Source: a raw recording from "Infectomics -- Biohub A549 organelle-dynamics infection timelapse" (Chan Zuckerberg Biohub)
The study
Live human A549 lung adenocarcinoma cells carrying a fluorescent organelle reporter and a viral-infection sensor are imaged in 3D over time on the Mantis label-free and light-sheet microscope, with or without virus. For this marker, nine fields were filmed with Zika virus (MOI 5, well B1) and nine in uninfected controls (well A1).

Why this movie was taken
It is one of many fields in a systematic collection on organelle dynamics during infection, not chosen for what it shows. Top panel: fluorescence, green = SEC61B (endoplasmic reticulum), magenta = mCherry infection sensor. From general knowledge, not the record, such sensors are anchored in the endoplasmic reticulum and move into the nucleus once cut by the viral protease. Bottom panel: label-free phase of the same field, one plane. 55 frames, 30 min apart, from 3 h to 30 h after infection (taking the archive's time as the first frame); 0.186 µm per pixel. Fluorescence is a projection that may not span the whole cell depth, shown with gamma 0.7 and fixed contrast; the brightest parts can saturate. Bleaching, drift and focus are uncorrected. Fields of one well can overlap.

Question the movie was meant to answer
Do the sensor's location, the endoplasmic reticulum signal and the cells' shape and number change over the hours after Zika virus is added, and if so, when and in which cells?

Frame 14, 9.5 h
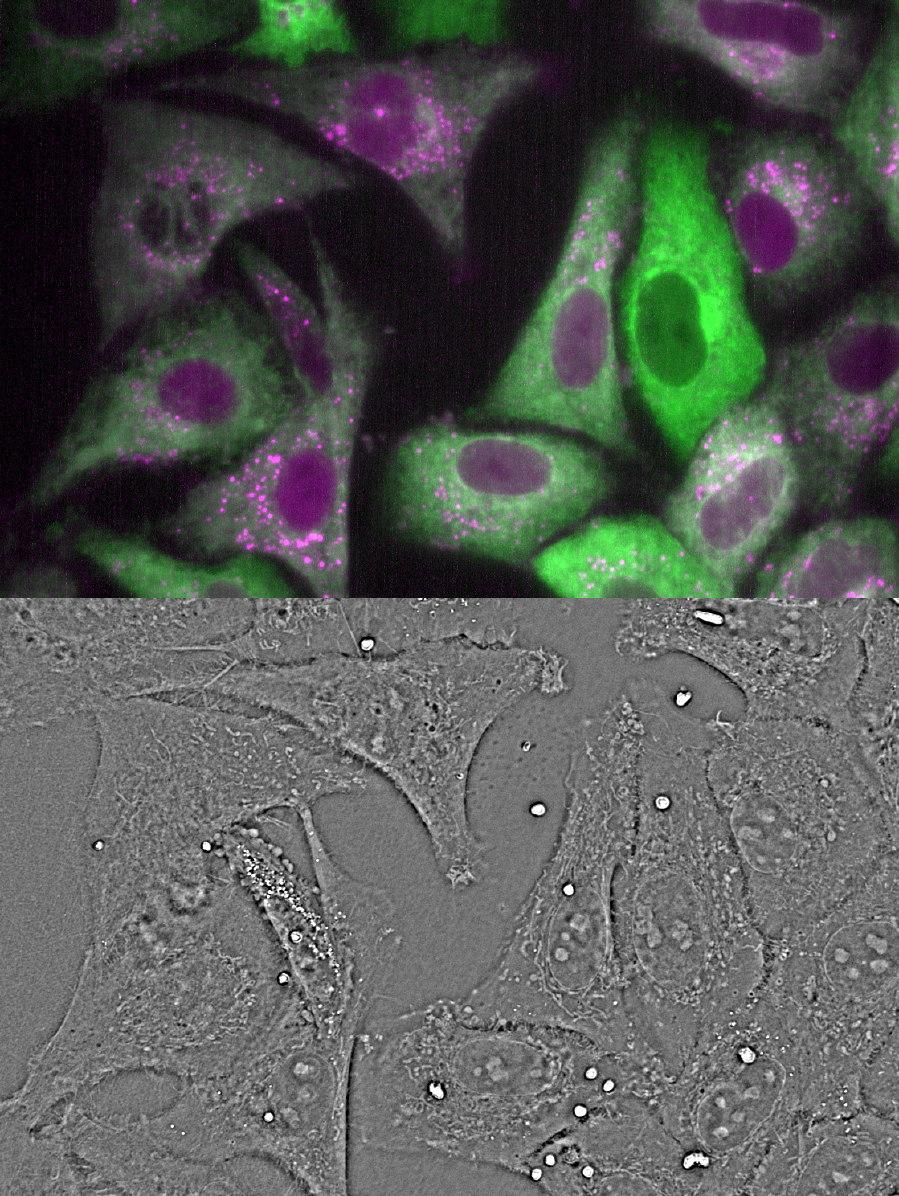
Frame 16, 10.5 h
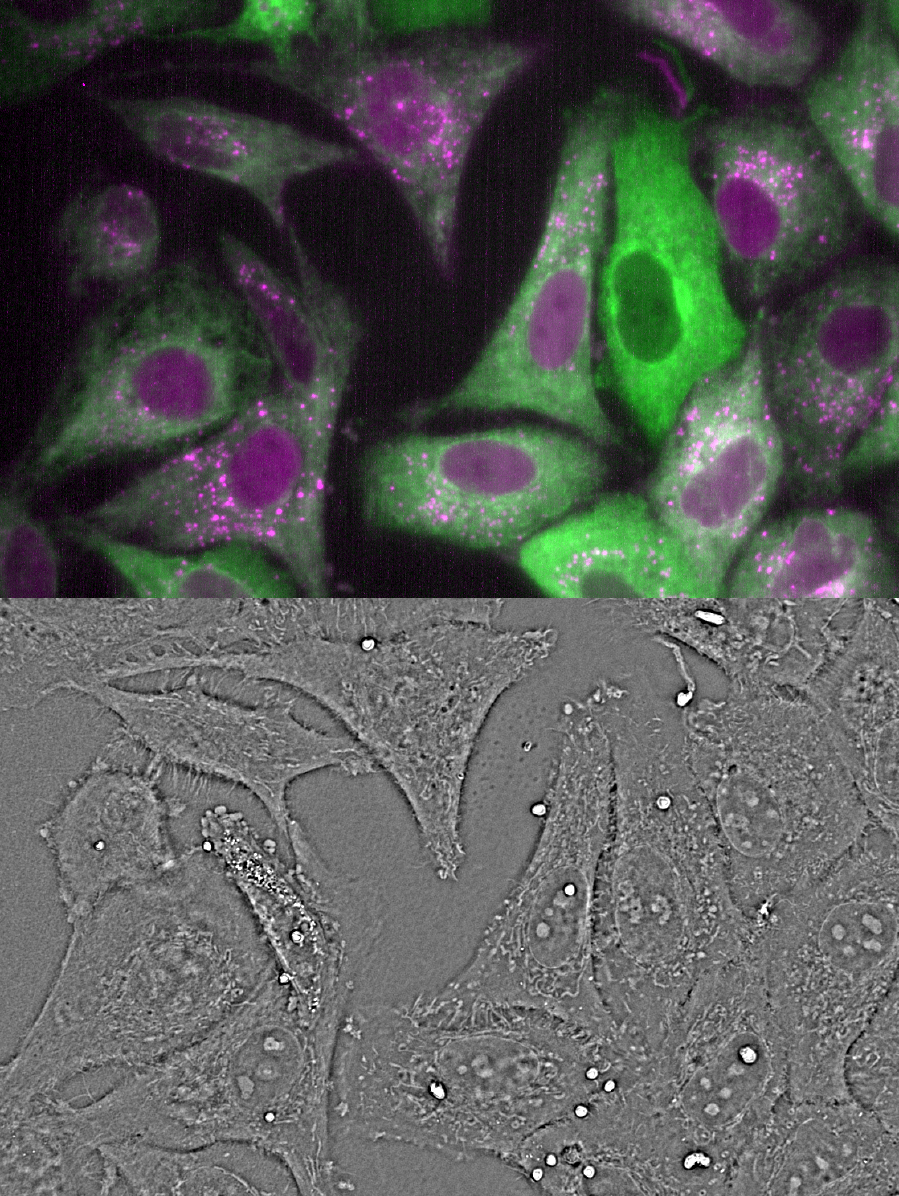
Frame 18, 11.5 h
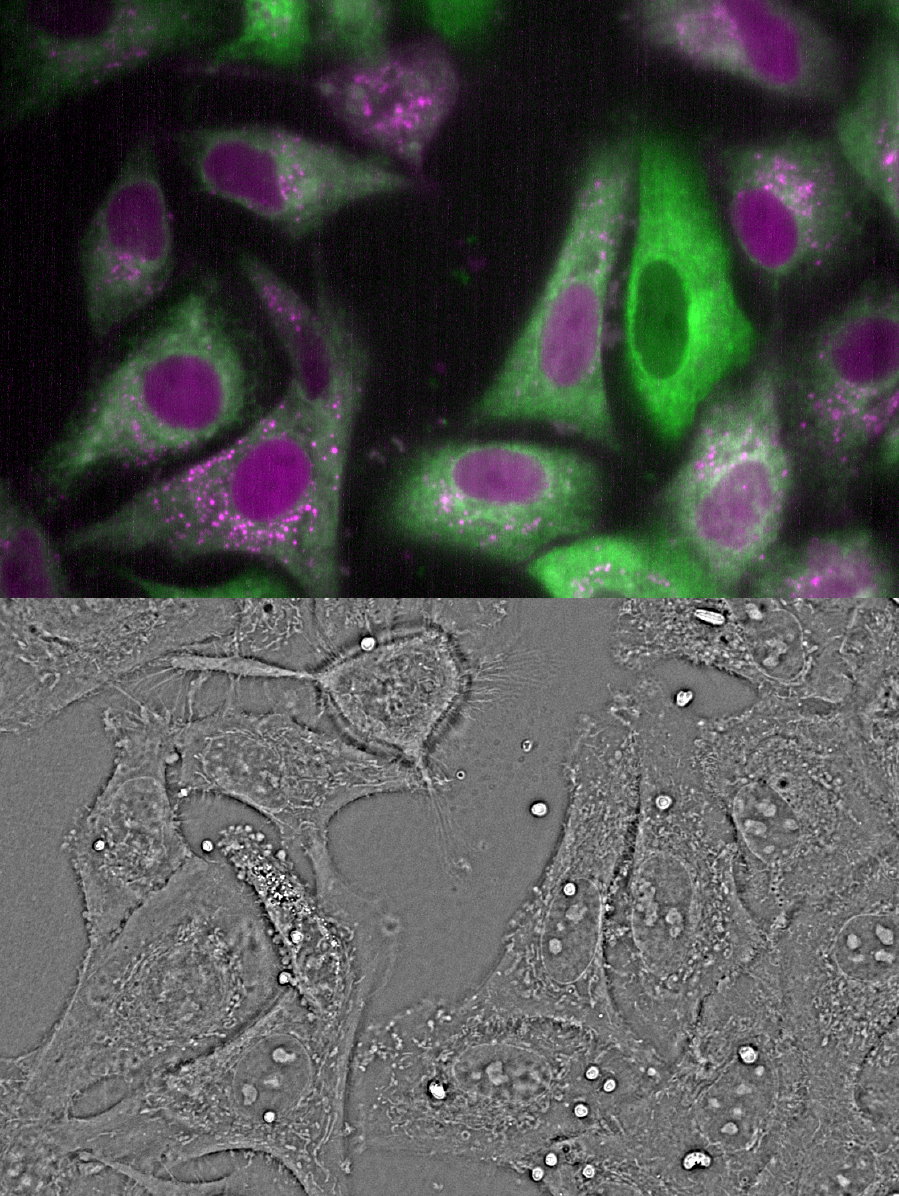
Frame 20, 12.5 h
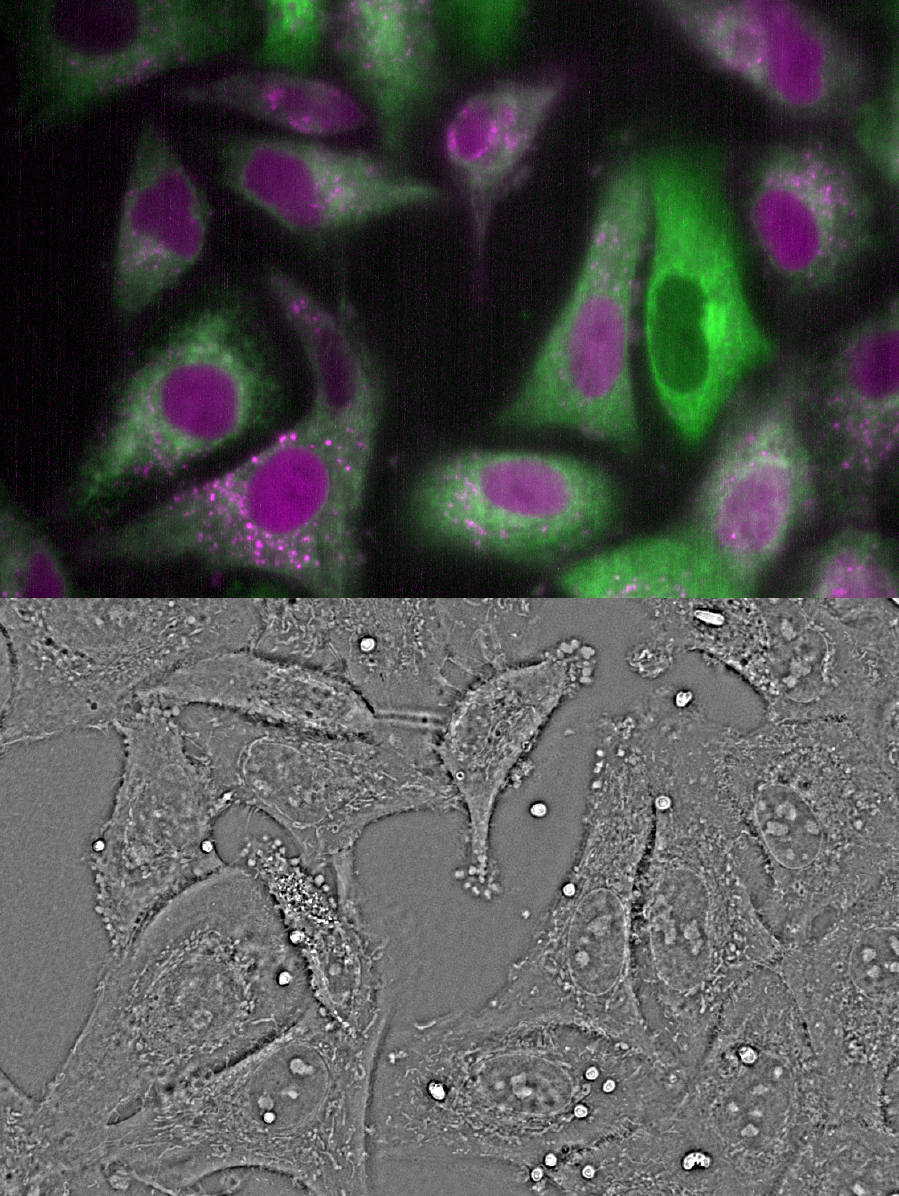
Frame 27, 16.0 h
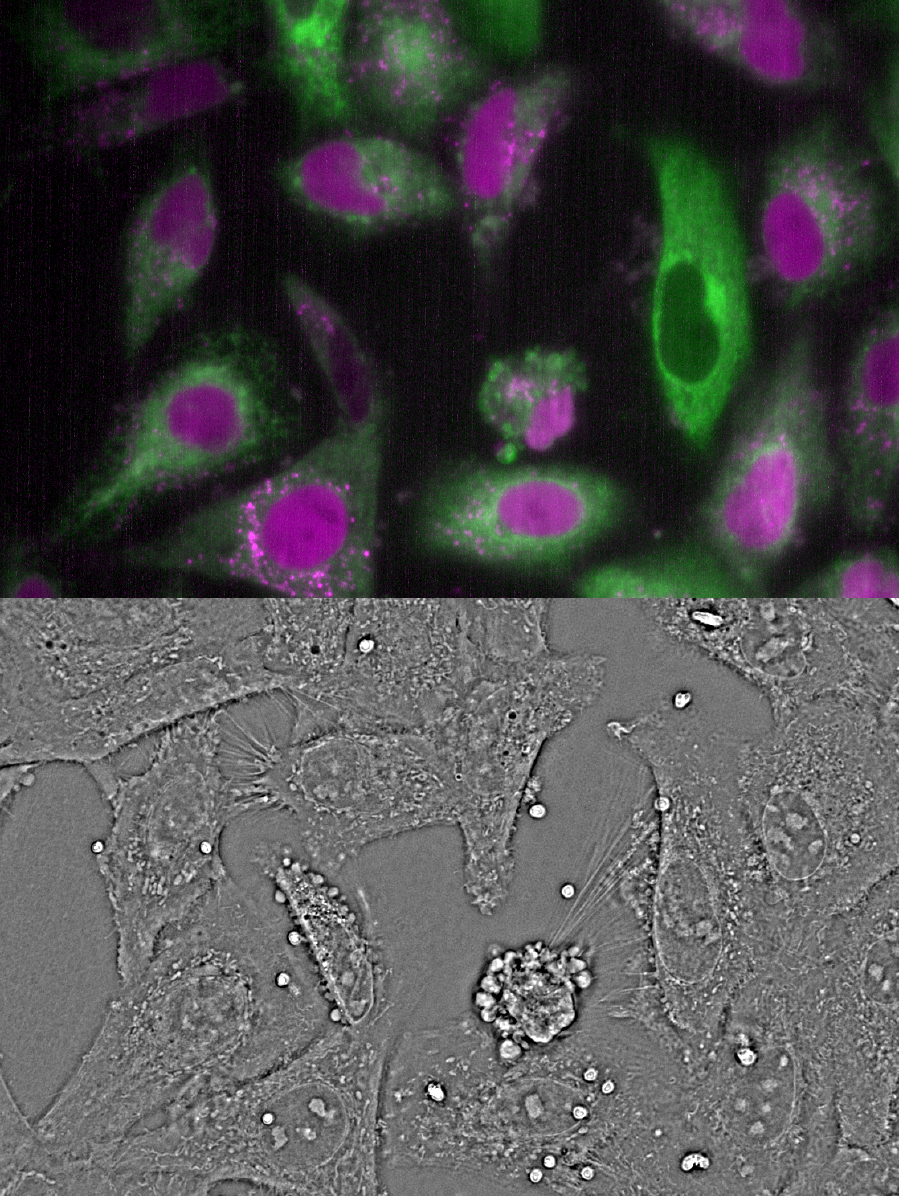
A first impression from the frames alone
A dense juxtanuclear ER patch persists for hours, leaves a compact bright focus in the mitotic cell, and a similar cap forms in one daughter. Frames: from about 9 h the mother holds a dense SEC61B patch in a nuclear dent. It remains at 18-19 h. After rounding, the ER is patchy at 19.5 h, but at 20.5 h one compact bright focus stands out, so the patch may not fully disperse as note 11 implied. The long daughter builds a dense cap at one end of its nucleus from about 26 h. The compact sister shows no such cap. Knowledge: flaviviruses gather ER into perinuclear compartments, and overexpressed ER membrane proteins can also stack ER. Inference: an ER assembly that resists mitotic dispersal and is unequally inherited, or a spindle-pole or overexpression effect that re-forms.

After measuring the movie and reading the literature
Dense ER patch lasts into cell division
In a culture given Zika virus, a bright clump of endoplasmic reticulum beside one cell's nucleus stayed visible as the cell rounded up to divide and then could not be picked out as one object in the daughters; a virus-made compartment is the leading but unproven explanation, because this cell never showed the infection signal.

What could not be tested comes first. There is no viral stain, centrosome marker or z-stack, SEC61B level was not matched in controls, and the main cell and both daughters never show nuclear sensor. Infection of this cell is therefore unproven.

The cell is the brightest SEC61B cell of a Zika-treated field. A dense ER patch sits in a dent of its nucleus from about 7.5 h and is clear from 11 h; earlier frames saturate. The first reader suspected it went patchy at 19.5 h and returned as a focus at 20.5 h. The frames are simpler: one body is visible in every frame from 19.0 to 21.0 h as the cell rounds, with p99/median 2.30, 2.39, 2.35, 2.30, 2.09, although its area falls from 36-44 to 20 µm2 as the cell outline shrinks, and another mask gives 1.83 at the end. At 21.5 h, with two daughters, no single body can be picked out. The long daughter's later cap is broad (144-209 µm2) and weakly graded (1.34-1.46). Unequal inheritance is not shown.

A second infected-well cell, in B_1_002001, has nuclear sensor, carries an ER crescent into mitosis (2.26, 68 µm2), and has dense juxtanuclear ER in both daughters by eye, but only one daughter measures clearly. That makes 2 of 2 cells, both selected for having a body; other infected-well divisions were not measured.

Controls cut both ways. Six of 7 control divisions measured 1.28-1.89, but one reached 2.73 with 23.6 µm2, overlapping the main cell. A mitotic focus alone is therefore not diagnostic, and ER gathering at centrosomes is published (PMC13337110). The main body differs in being clear for 8 h before rounding. Control daughters can also show bright juxtanuclear ER.

Compact bodies occur in sensor-positive cells in both other infected fields and none so compact was recognised by eye in three controls, but an automatic count did not separate the wells. The nearest work, PMC10754076, describes perinuclear ER compartments in live flavivirus infection; what is left as new is following one into division.

Could the data processing have made it? Saturation cannot explain the mitotic focus: frames sampled from 27 to 41 had no saturated pixels, and intensities were linearised. But the projection may add thickness, and red rises with green in patch, focus and cap, so thickness is not excluded.

I put 50% on a virus-type compartment lasting into mitosis. Seven literature searches found no paper describing that. It is a lead from two cells.

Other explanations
1. Centrosomal or spindle-pole ER, about 20%. For: 1 of 7 control divisions measured (A_1_001000, frame 20) reaches 2.73 with 23.6 µm2, which overlaps the main cell's 19.6-28.9 µm2 in frames 35-37; published in uninfected cells (PMC13337110). Against: the other 6 control divisions give 1.28-1.89; that control cell shows no interphase body in frames 15-19 by eye, whereas the main body is clear for 8 h before rounding. No spindle marker, so not excluded; an interphase body at the centrosome could also simply stay there.
2. Overexpressed SEC61B stacking ER, about 15%. For: brightest cell, no nuclear sensor; another sensor-dark green cell in B_1_002001 has bright juxtanuclear ER. Against: bodies also in moderately bright sensor-positive cells; bright control cells show none so compact by eye, but level was not matched.
3. Thickness or overlap in projection, about 15%. For: red is raised with green in the mother patch (1.2-2.2), mitotic focus (1.4-1.9) and cap (2.0-2.3), as thickness, ER enrichment or bleed-through would give. Against: keeps its place in a nuclear dent through shape change. For the CAP, crowding of cytoplasm to one end of a long nucleus is as likely as anything else.
4. Unequal inheritance of an intact body: not supported. No intact body at frame 38.

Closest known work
Nearest: PMC10754076 (opened, passages): flavivirus concentrates ER into perinuclear main replication compartments, live; movement microtubule-independent; cluster division rarely seen. Same: compact perinuclear ER body. Left as new: following such a body into host-cell division; the word search for mitosis, mitotic and daughter returned no passage on cell division.
PMC13337110 (opened, passages): mitotic tubular ER gathers at centrosomes through RTN4. Same: mitotic ER focus. Differs: gathered on mitotic entry, not carried over, and not infection.
PMC13517270 (opened, no match for mitosis or division terms): Zika NS3-driven compartment beside the nucleus.
PMC8430881 (opened, no match for mitosis terms): OSER from an ER membrane protein.
PMC8435300, PMC5180086, PMC4554919 (not opened; abstracts): Zika viral factories by tomography; Zika mitotic abnormalities in neural progenitors; asymmetric ER partitioning in fly neuroblasts.

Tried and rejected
Automatic local-contrast blob count, 3 infected against 3 control fields: late means 11.7, 15.7, 12.0 against 10.2, 7.9, 14.1 per frame. It caught visible bodies and many cell edges; it does not support a difference, so that comparison rests on my eye, unblinded. Daughter dense-area shares: small main daughter's masks merged with neighbours in several frames, and the left B_1_002001 daughter's mask was mostly dense ER, so inheritance shares are not used. A rounding cell in B_1_001001 gains a compact body after rounding; no division seen, not counted. Control masks in A_1_000002 frame 11 and A_1_001002 frame 45 ran into other material. First script failed.

